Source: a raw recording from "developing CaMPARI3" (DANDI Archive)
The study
CaMPARI is a fluorescent calcium sensor that violet light converts permanently from green to red while calcium is high. Its fluorescence also dims reversibly on binding calcium, so active neurons get darker (opposite sign to GCaMP). The authors expressed CaMPARI1 and candidate variants in mice with viral vectors and compared them by two-photon imaging of living visual cortex.

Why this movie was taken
It is one of many such recordings, here of CaMPARI1 variant 18, delivered by retro-orbital injection of a PHP.N-capsid virus (mouse age P60). Recorded during visual stimulation (type and timing not stored), 950 nm excitation, about 130 µm deep by the recording's name. Left: fluorescence. Right: same area, fall below each pixel's 85th percentile in this clip, in noise units (white = dimmer than baseline). 150 frames, 0.4 s apart (12 raw frames averaged, 30 Hz), 0 to 59.6 s, from late in a longer recording. The view is a 172x172 px crop of 512x512, enlarged 2-fold and smoothed; crop and excerpt were placed using the authors' traces, not at random. No motion or bleaching correction; flickering mottle on the right is noise, and movement, bleaching, stray light or vessel shadows can also show. Spatial scale not recorded; the picture may be rotated or mirrored.

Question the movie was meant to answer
Does this variant's fluorescence change over time in living cortex during visual stimulation, and if so where, when and in which direction?

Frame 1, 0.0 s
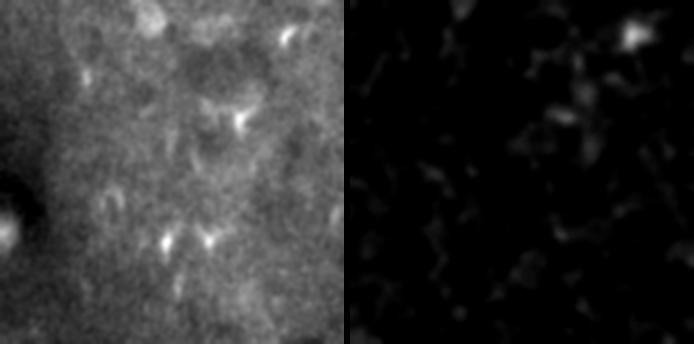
This is upper-layer visual cortex in a living mouse, probably layer 2/3 at about 130 µm, where neuron cell bodies sit in a dense neuropil of dendrites and axons. The cells carry CaMPARI1 variant 18. When a neuron fires, voltage-gated channels admit calcium, the sensor binds it, and its green-state fluorescence falls; as pumps clear the calcium, fluorescence should recover. Without violet light, only this reversible dimming is expected. The experiment asks whether visually driven firing produces it.

The sensor gives a diffuse neuropil glow, with a few bright compact or branched bodies and a faint ring that could be cytoplasm around an unlabelled nucleus. The bright bodies may be strongly expressing cells or processes, or autofluorescent material. The dark band at one side is probably a blood vessel or its shadow.

At the start, one small bright body is already clearly below its own baseline, while weaker dimming marks a few patches near the branched body and most of the tissue stays near baseline. Such local dimming fits raised calcium in one cell or process, but a slight tissue shift would also dim a small, sharp-edged object, so its time course, and whether neighbouring bodies change with it, must decide.

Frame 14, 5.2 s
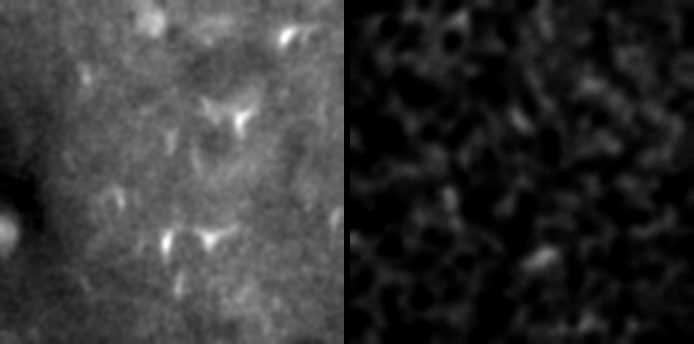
The small bright body returns to its baseline over about 3 s, and a different change follows: from about 4.4 s much of the neuropil dims weakly together, reaching nearly 3% on average by 5.2 s. If this is calcium, many axons and dendrites are probably active at once, as a shared visual input would make them, each binding sensor and losing a little fluorescence. A fall in light reaching the plane, or extra absorption by blood, could also dim the whole tissue, so recovery and repetition matter.

The clearest patch lies beside the paired bright bodies, with fainter ones near the ring-shaped cell. These are small and not yet separable from noise.

The first dimming remains unexplained. It started about 7% deep, covered the whole body rather than one flank, and shrank smoothly by more than half within 1.6 s, while the tissue stayed registered sideways. That excludes a sideways shift as the cause and would suit calcium being cleared after activity before the clip began. A small change in depth, also suggested by a slight dimming of one of the paired bodies, could do the same.

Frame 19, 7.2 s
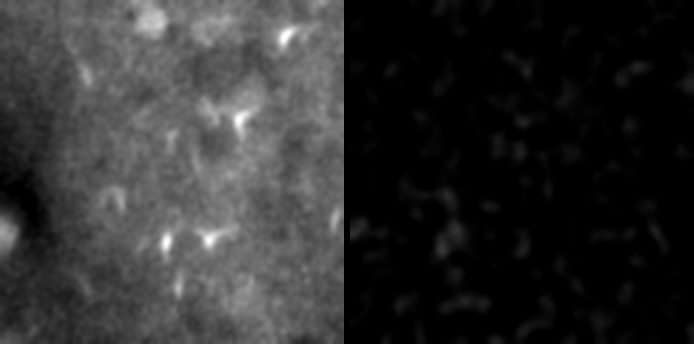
The neuropil regains its brightness: the widespread weak dimming holds until about 6.0 s, fades from 6.4 s and is nearly gone by 7.2 s, so the episode lasts roughly 2.5 s. Full recovery rules out bleaching or photoconversion. It fits a brief burst of shared activity, with pumps then clearing calcium and the sensor returning to its brighter, calcium-free state, but a passing change in light or focus would recover too.

The structures do not keep the same time. The patch beside the paired bodies weakens by 6.0 s, while a short thin process near the branched body and the area around the hook-shaped cell dim most at about 6.0 s. Separate timing could mean separate cells or dendrites firing. However, as the tissue recovers, the hook-shaped cell shows a fuller arch and a small body nearer the vessel gains a thin extension, so the imaged plane probably moved again. That weakens a calcium reading of these sharp-edged structures more than of the diffuse neuropil.

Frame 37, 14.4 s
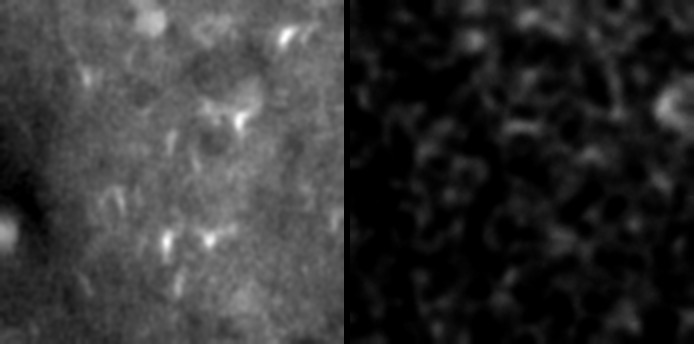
A second episode of widespread dimming has begun, and this time one neuron probably stands out. The tissue stays near baseline for about 6 s and is at its brightest near 12.4 s. Between 13.2 and 14.4 s much of the neuropil then falls below baseline, reaching about the same depth as at 5.2 s. The return of the dimming about 9 s after the first onset fits another bout of shared, perhaps visually driven activity, though two episodes do not establish a rhythm.

The strongest dimming forms a crescent around a spared centre, at the edge of the tissue farthest from the vessel. It leads the neuropil: at 13.6 s this site has lost nearly 5% while the surrounding tissue has lost little more than 1%, and by 14.4 s it has lost nearly 8%. This is what calcium in a cell body would give if the sensor fills the cytoplasm but not the nucleus. The cell barely stands out in plain fluorescence, so displacement of a bright edge is a weaker explanation here.

The thin dimming streaks are less secure. The hook-shaped and branched bodies change outline slightly at 14.4 s, so a small depth change may contribute to them. Recovery of the crescent is the next test.

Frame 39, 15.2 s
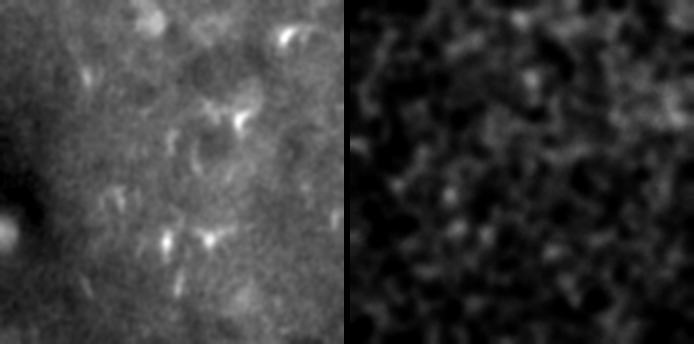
The neuropil's dimming deepens and spreads more evenly, to nearly 4% on average by 15.2 s, the low point of this bout so far. The crescent-shaped cell stops standing out, but mainly because its surroundings catch up: its site is still more than 6% below baseline at 15.2 s, against nearly 8% at 14.4 to 14.8 s. If it is a neuron, it became active slightly before the surrounding axons and dendrites and remains active with them. The diffuse loss fits shared input better than one cell's firing, but a fall in light or focus would also look this way.

The long curved streak and the short bar beside the branched body fade over the same 0.8 s, as the hook-shaped cell regains a fuller arch, so a small depth change may explain them. It explains the crescent less well, because that site does not recover with them. A compact spot above the branched body persists, possibly a process with raised calcium, but it is only slightly above the flicker.

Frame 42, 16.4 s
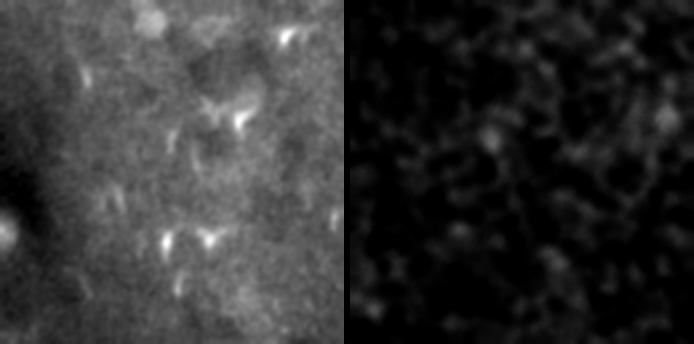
The neuropil begins to recover from its second bout of dimming. Loss is near its greatest at 15.2 to 15.6 s, almost 4% on average, and about a third of it has been regained by 16.4 s. A slow return of this kind fits calcium being cleared and the sensor becoming bright again, and argues against bleaching or photoconversion. It does not exclude slow swings in light, blood absorption or focus.

Two compact patches stand out from the tissue at 16.0 and 16.4 s. One lies near the edge farthest from the vessel, at the site of the earlier crescent, and is still about 6% below baseline. It is probably the same cell, staying active or still clearing calcium while its neighbours recover, though the spared centre no longer shows. The other, on the vessel side of the ring-shaped cell, could be a cell or process doing the same.

The bar below the branched body reappears at 15.6 s and fades by 16.4 s, and the compact spot above that body has broken up. These small features are near the flicker, and slight changes of outline in the paired bodies leave a small depth change possible.

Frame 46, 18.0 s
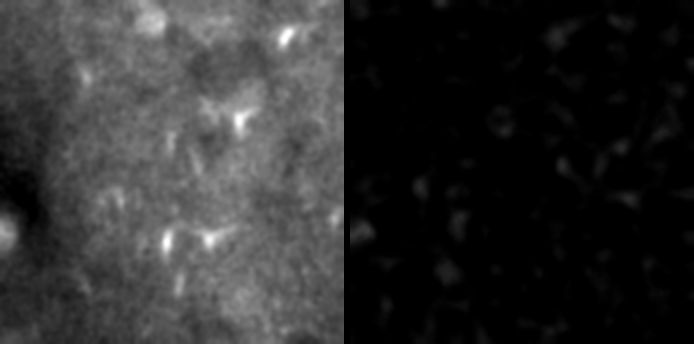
The neuropil completes its recovery from the second bout: it is within about 1% of baseline by 17.2 s and stays there to 18.0 s, as expected once calcium is cleared and the sensor returns to its brighter, calcium-free state.

The far-edge patch at the crescent's site recovers later. It is still 5% below baseline at 16.8 s, when the tissue has regained more than half its loss, and about 3% below at 17.2 s. This is probably a cell that was active longer, or that clears calcium more slowly, than the thin axons and dendrites around it.

A faint ring with a spared centre appears on the vessel side of that patch, clearest at 16.8 s and broken into arcs by 17.6 to 18.0 s. It lies more than two cell widths from the crescent, so it is not the same cell. Its rim is no dimmer than the average neuropil, and only its centre is spared, so it is probably leftover neuropil dimming around a dark gap rather than an active neuron.

The paired bodies join through a clearer arch from 17.2 s, so a small depth change remains possible.

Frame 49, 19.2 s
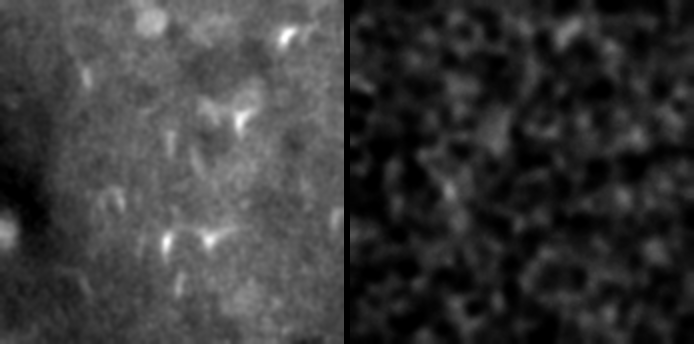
The neuropil enters a third bout of dimming. Most of it stays near baseline through 18.4 s, then loses fluorescence in many places at 18.8 s and more widely at 19.2 s. If this is calcium, many axons and dendrites are again becoming active together, and calcium-bound sensor is accumulating. Because this onset follows the second by only 5 to 6 s, the roughly 10 s spacing of the first two bouts was not a fixed rhythm.

One local patch, on the vessel side of the branched upper body, grows with the bout. A faint small ring there at 18.0 s gives way to a filled, elongated patch by 19.2 s, perhaps a cell or thick process with rising calcium, though it lacks the spared centre of a nucleus. A smaller spot beside the hook-shaped cell also strengthens from 18.4 s.

The paired bodies keep their connecting arch, so a large plane shift is unlikely. The small body nearer the vessel lengthens, however, so slight movement remains possible, as does a fall in light.

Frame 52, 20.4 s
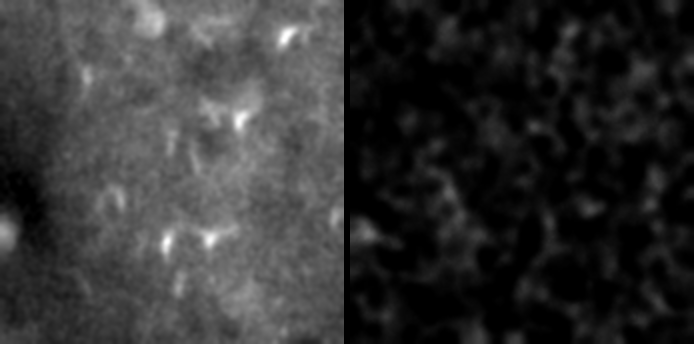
The neuropil's third bout peaks at about 19.6 s, the deepest so far at just over 4% on average, then recovers quickly but only in part. About half of the loss is regained within 0.8 s, and by 20.4 s the tissue is still more than 2% below baseline, with dimming spread thinly over it. If it is calcium, the shared activity fell off sharply and clearance began promptly, but some axons and dendrites were still active or still loaded; a passing change in light or blood absorption could also do this.

The elongated patch beside the branched body now looks more like part of one structure. At 19.6 s a thin, curved streak runs from it away from the paired bodies, as a dendrite leaving a cell body might. The streak breaks up by 20.0 s, before the patch fades at 20.4 s. A small blood vessel could trace a similar shape, so a neuron is only a guess.

The round body beside the vessel dims from 20.0 s as the neuropil recovers, and a streak along the hook-shaped cell persists while its arch fills out. A slight change in depth, or movement of the vessel wall, probably explains both better than firing does.

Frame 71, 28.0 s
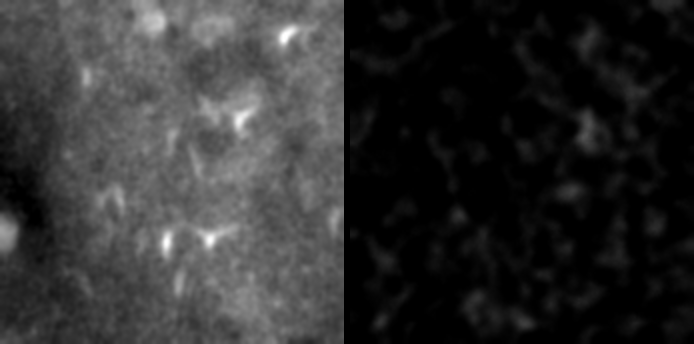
The neuropil does not settle after its third bout but dims twice more, less deeply. It recovers only to about 2% below baseline at 20.8 to 21.2 s, dims again to nearly 3% at 21.6 to 22.4 s, brightens by 23.6 s, and dims to the same depth at 24.4 to 25.2 s before recovering by 26.4 s. Each dip is almost as deep as the first bout of the recording. If these are calcium, axons and dendrites were recruited together again at intervals of about 2.5 to 3 s, with incomplete clearance between; slow swings in blood absorption or light could also repeat in this way. From 26.4 to 28.0 s the tissue is quieter, about 1 to 1.5% below baseline.

The site of the earlier crescent near the far edge takes part in both dips and loses about 5%, roughly twice the surrounding neuropil. A loose ring there at 22.8 s narrows to a spot by 24.0 s. This suits a cell that is active whenever its neighbours are, but the excess is small.

The dimming on one of the paired bodies and its arm at 21.6 to 22.0 s, and on the branched body's stem at 28.0 s, follows bright structure, so a slight depth change explains it better than firing.

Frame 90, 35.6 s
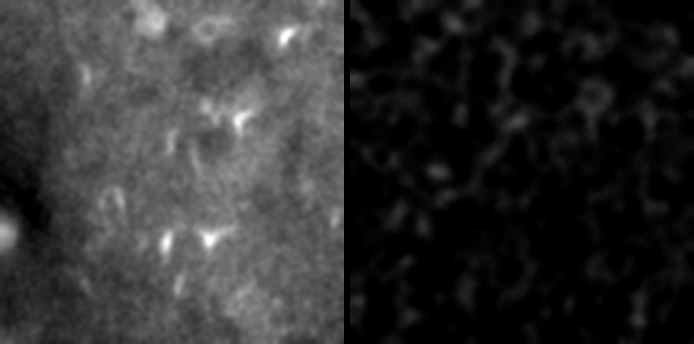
The neuropil spends about 6 s close to its calcium-free state and then begins to dim again. Scattered dimming at 29.2 to 32.0 s is shallow, about 1% on average. By 33.2 to 34.4 s almost all the tissue is near its brightest, quieter than at 26.8 s, so any shared activity had probably lapsed and calcium was low. Between 34.4 and 35.6 s, fluorescence falls by about 2% over most of the tissue, somewhat more on the ring-shaped cell's side than around the paired bodies. This may be another bout starting.

A ring of dimming with a short stalk appears beside the branched body, where there is a faint haze of sensor. It could be a neuron with raised cytoplasmic calcium around a spared nucleus, its stalk a dendrite; its site has lost over 4%, several times its surroundings. However, the stalk overlies the branched body's stem, and the ring-shaped cell shows a clearer dark centre at the same moment. A small depth change therefore remains possible, and the ring's recovery will matter.

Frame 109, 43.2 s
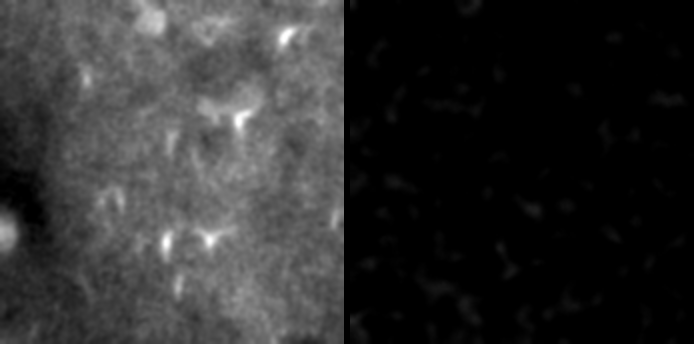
One neuron almost certainly fires here, the clearest activity so far. Beside the branched body, where a weak ring stood at 35.6 s, the site stays about 4% low until 36.8 s, falls steeply from 37.2 s and reaches about 15% below baseline at 38.0 s, over an area the size of a cell body. It regains half of this in about 2 s, is a faint crescent at 40.8 s and is back at baseline by about 42.8 s. This quick fall and slower return fit a burst of spikes admitting calcium, which binds the sensor and is then pumped out. The haze that marks the cell itself fades and returns, while the branched body keeps its place and the tissue around loses far less, so movement or a change in light cannot explain it.

The neuron does not fire in silence. The neuropil's dimming that began by 35.6 s persists, deepens to a little over 2% on average at 37.6 to 38.0 s as the neuron fires, eases by 40.0 s, and returns to about 2% at 41.2 s. The cell's burst therefore coincides with a weak shared bout, as common input could arrange, and the early ring looks like weak activity of the same cell.

By 43.2 s nearly all the tissue is at its brightest, and the haze at the cell's site is as bright as before the event, so its sensor is probably calcium-free again.

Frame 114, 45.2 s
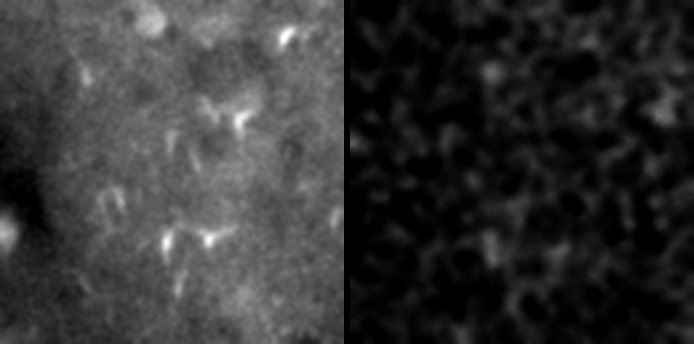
The neuropil begins its fourth strong bout of widespread dimming, after about 1.5 s with nearly all the sensor at its brightest, as expected when calcium is low. Scattered patches lose fluorescence at 44.4 s, and by 45.2 s dimming of nearly 3% forms a mesh across most of the tissue. If this is calcium, many axons and dendrites are becoming active within about a second, as shared input would make them. The gaps include the dark area above the branched body, but sensor-poor tissue would show little change under either calcium or a fall in light.

One patch near the far edge grows from a thin arc at 44.4 s into a compact area by 45.2 s, where it has lost about 7%, more than twice its surroundings. It lies at the site of the crescent of 14.4 s and again leads the neuropil slightly, so it is probably the same cell or thick process, although no spared centre is clear this time.

The haze beside the branched body thins while its side arm and a fine process below it sharpen. A small depth change may therefore contribute to the dimming there, although the haze marks a neuron that could itself be weakly active.

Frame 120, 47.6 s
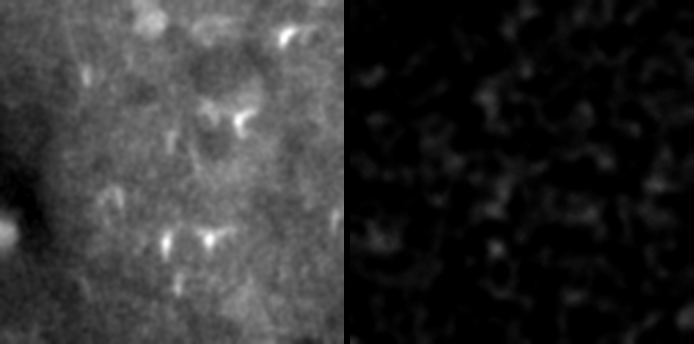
The neuropil's fourth strong bout peaks at 45.6 to 46.0 s, at about 3% on average and strongest on the side away from the vessel, then fades slowly. By 46.8 s it has regained a third of the loss and by 47.6 s about half, so low-level dimming remains at the end of this interval. If this is calcium, shared axonal and dendritic activity declined and pumps returned much of the sensor to its brighter state. The hook-shaped cell regains its fuller arch from 46.8 s as the tissue recovers, as in earlier bouts, so a small depth change may contribute to these dips.

Beyond the branched body, a short streak lengthens and forks by 46.0 s, then fades to a remnant by 47.2 s. It could be an active dendrite, but a branching capillary shifting through the plane could look similar.

The far-edge patch outlasts the neuropil: it is still more than 5% below baseline at 46.8 s, where it looks like a crescent, and near 2.5% by 47.6 s. The same site was slow to recover after the second bout, which modestly strengthens the case for one cell that stays active longer, or clears calcium more slowly, than its surroundings.

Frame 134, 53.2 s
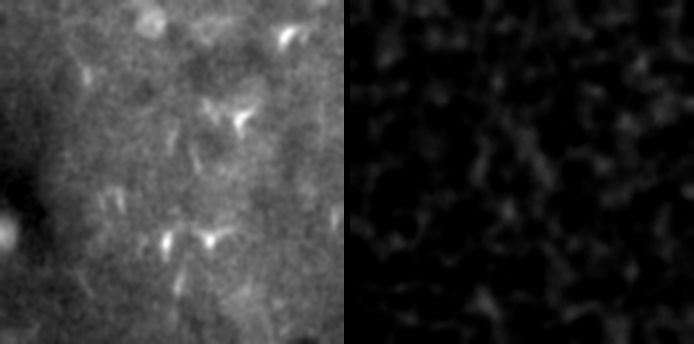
The neuropil returns to a quiet, mostly calcium-free state and then probably starts a fifth strong bout. Leftover dimming of about 1.5% lasts to 49.2 s and then fades, and by 52.4 s nearly all the tissue is as bright as in the earlier lulls. By 53.2 s weak dimming of about 2% forms a mesh, denser on the side away from the vessel. If this is calcium, many axons and dendrites became active together within 0.8 s, though it is still fainter than the earlier peaks. The hook-shaped cell's arch opens into two prongs and the fine process below the branched body sharpens, as at the last onset, so a small depth change could again contribute. The streak beside that process is therefore weak evidence for an active dendrite.

One compact spot dims at 48.4 s, beyond the arm of the paired bodies, and is mostly gone by 49.6 s. It may be a small process or part of a cell briefly admitting calcium, but it is smaller and weaker than the neuron at 38.0 s and shows no spared nucleus. Faint patches close by at 49.6 and 51.2 s do not clearly repeat it.

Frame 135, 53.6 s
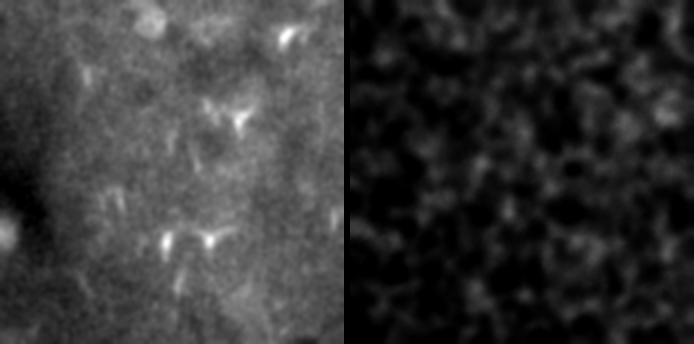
The neuropil's suspected fifth strong bout is now established: within 0.4 s the faint mesh of dimming strengthens from 2% to over 3% and spreads over most of the tissue, still densest on the side away from the vessel. If this is calcium, more axons and dendrites have joined the shared activity, and calcium-bound sensor is accumulating faster than clearance can reverse it.

One patch near the far edge stands out. Only a faint smudge at 53.2 s, it is now the strongest local dimming, about 7% deep and compact, with a weaker arc on one side. It lies where the crescent appeared at 14.4 s and the patch at 45.2 s, so it is probably the same cell taking part again, with cytoplasm partly surrounding a nucleus.

The streak beside the fine process below the branched body breaks up as the bout grows, and that process softens slightly, so the streak was at best weak evidence for a dendrite. The hook-shaped cell keeps its two prongs and the branched body its shape, so a large shift is unlikely, but a fall in light or more absorption by blood remains possible.

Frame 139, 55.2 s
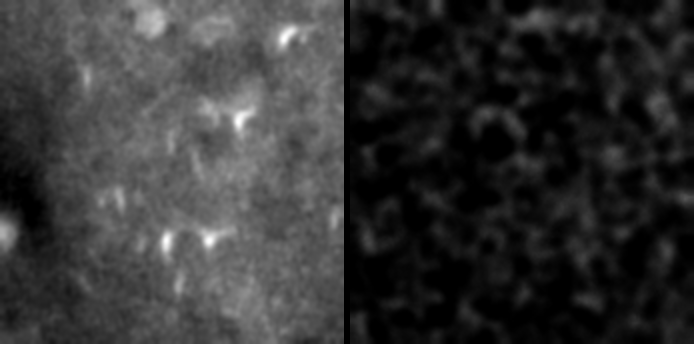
The neuropil's fifth strong bout is deepest at 54.0 to 54.4 s, almost 4% on average, then begins to recover: dimming thins by 54.8 s, but about 70% of the loss remains at 55.2 s. A fall within a second and a slower return resemble the earlier bouts and fit shared activity followed by calcium clearance. The hook-shaped cell's two prongs also merge and change shape, so a small depth change may again contribute.

Near the far edge, the compact patch flattens into a bar at 54.0 to 54.4 s, then becomes a broken, fading crescent. It is still about 5% below baseline at 55.2 s, nearly twice its surroundings. This is the third strong bout in which the same site dims more than the neuropil and stays low, which favours one cell, active longer or clearing calcium more slowly.

A second arc, on the vessel side of the branched body, is faint at 54.4 s and clearest around a spared centre at 55.2 s. It is no stronger than the mottle elsewhere, so it is weak evidence for a neuron. A small ring beyond the paired bodies' arm, near the 48.4 s spot, appears by 54.0 s and fades by 54.8 s, perhaps a briefly active cell.

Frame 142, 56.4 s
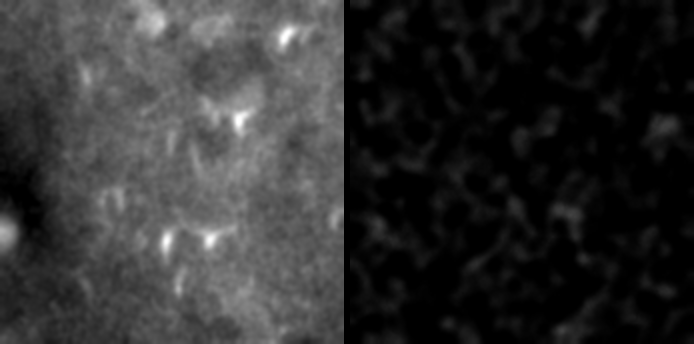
The neuropil continues to recover from the fifth strong bout, but slowly: average loss falls from about 2.5% at 55.6 s to 1.6% at 56.4 s, so some dimming is still spread over the tissue. If the bout was calcium, axons and dendrites have cleared most of it while part of the sensor remains bound. The hook-shaped cell's prongs rejoin into an arch and a thin arch links the paired bodies more clearly, as after earlier bouts, so a recurring small change in depth remains a rival explanation.

The arc on the vessel side of the branched body breaks up by 55.6 s and is gone by 56.0 s, fading along with the neuropil. That gives little reason to treat it as a separate neuron.

Near the far edge, the patch at the crescent's site changes from an elongated smear to a compact area at 56.0 and 56.4 s, now only slightly dimmer than its surroundings. A cell or thick process finishing its calcium clearance could do this, but it is faint and shows no spared nucleus. A small patch near the paired bodies' arch is more likely movement, since the arch changed too.

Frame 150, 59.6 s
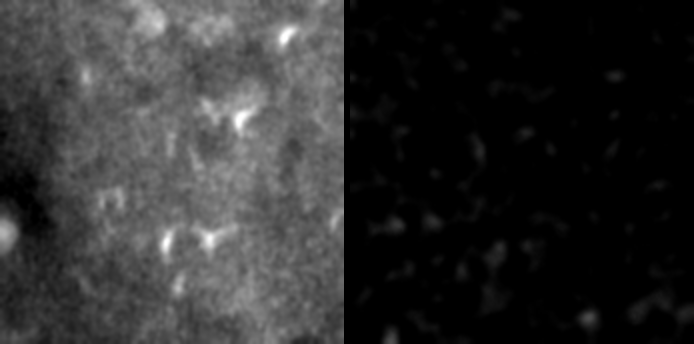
The neuropil ends the recording quiet: average dimming is down to about 1% by 57.2 s, lingers near that level to 58.4 s, and is gone by 59.2 to 59.6 s. If the fifth strong bout was calcium, clearance is now essentially complete and most sensor is calcium-free. The far-edge patch is lost by 57.6 s. Small patches at 59.6 s are too faint to call firing.

The hook-shaped cell opens into prongs at 57.6 to 58.0 s and closes into an arch by 58.4 s without a strong bout. Whatever changes its outline does not always dim the tissue, and the tissue never moves sideways by a visible amount, which weakens movement as the explanation for the bouts.

Over the minute this variant dims reversibly, most convincingly in one neuron at 38.0 s. Seven of the shared dips, including the one in which that neuron fired, recur at about 8 s spacing, while three others fall outside it. In another mouse with this variant, shared dimming returned every 8 s at nearly the same point of the recording's frame clock. A repeating visual stimulus is therefore a likely driver. It need not act through calcium alone: in other work, grating onset lowered the fluorescence of calcium-insensitive GFP in mouse visual cortex, because dilating vessels block light (PMC12119086).

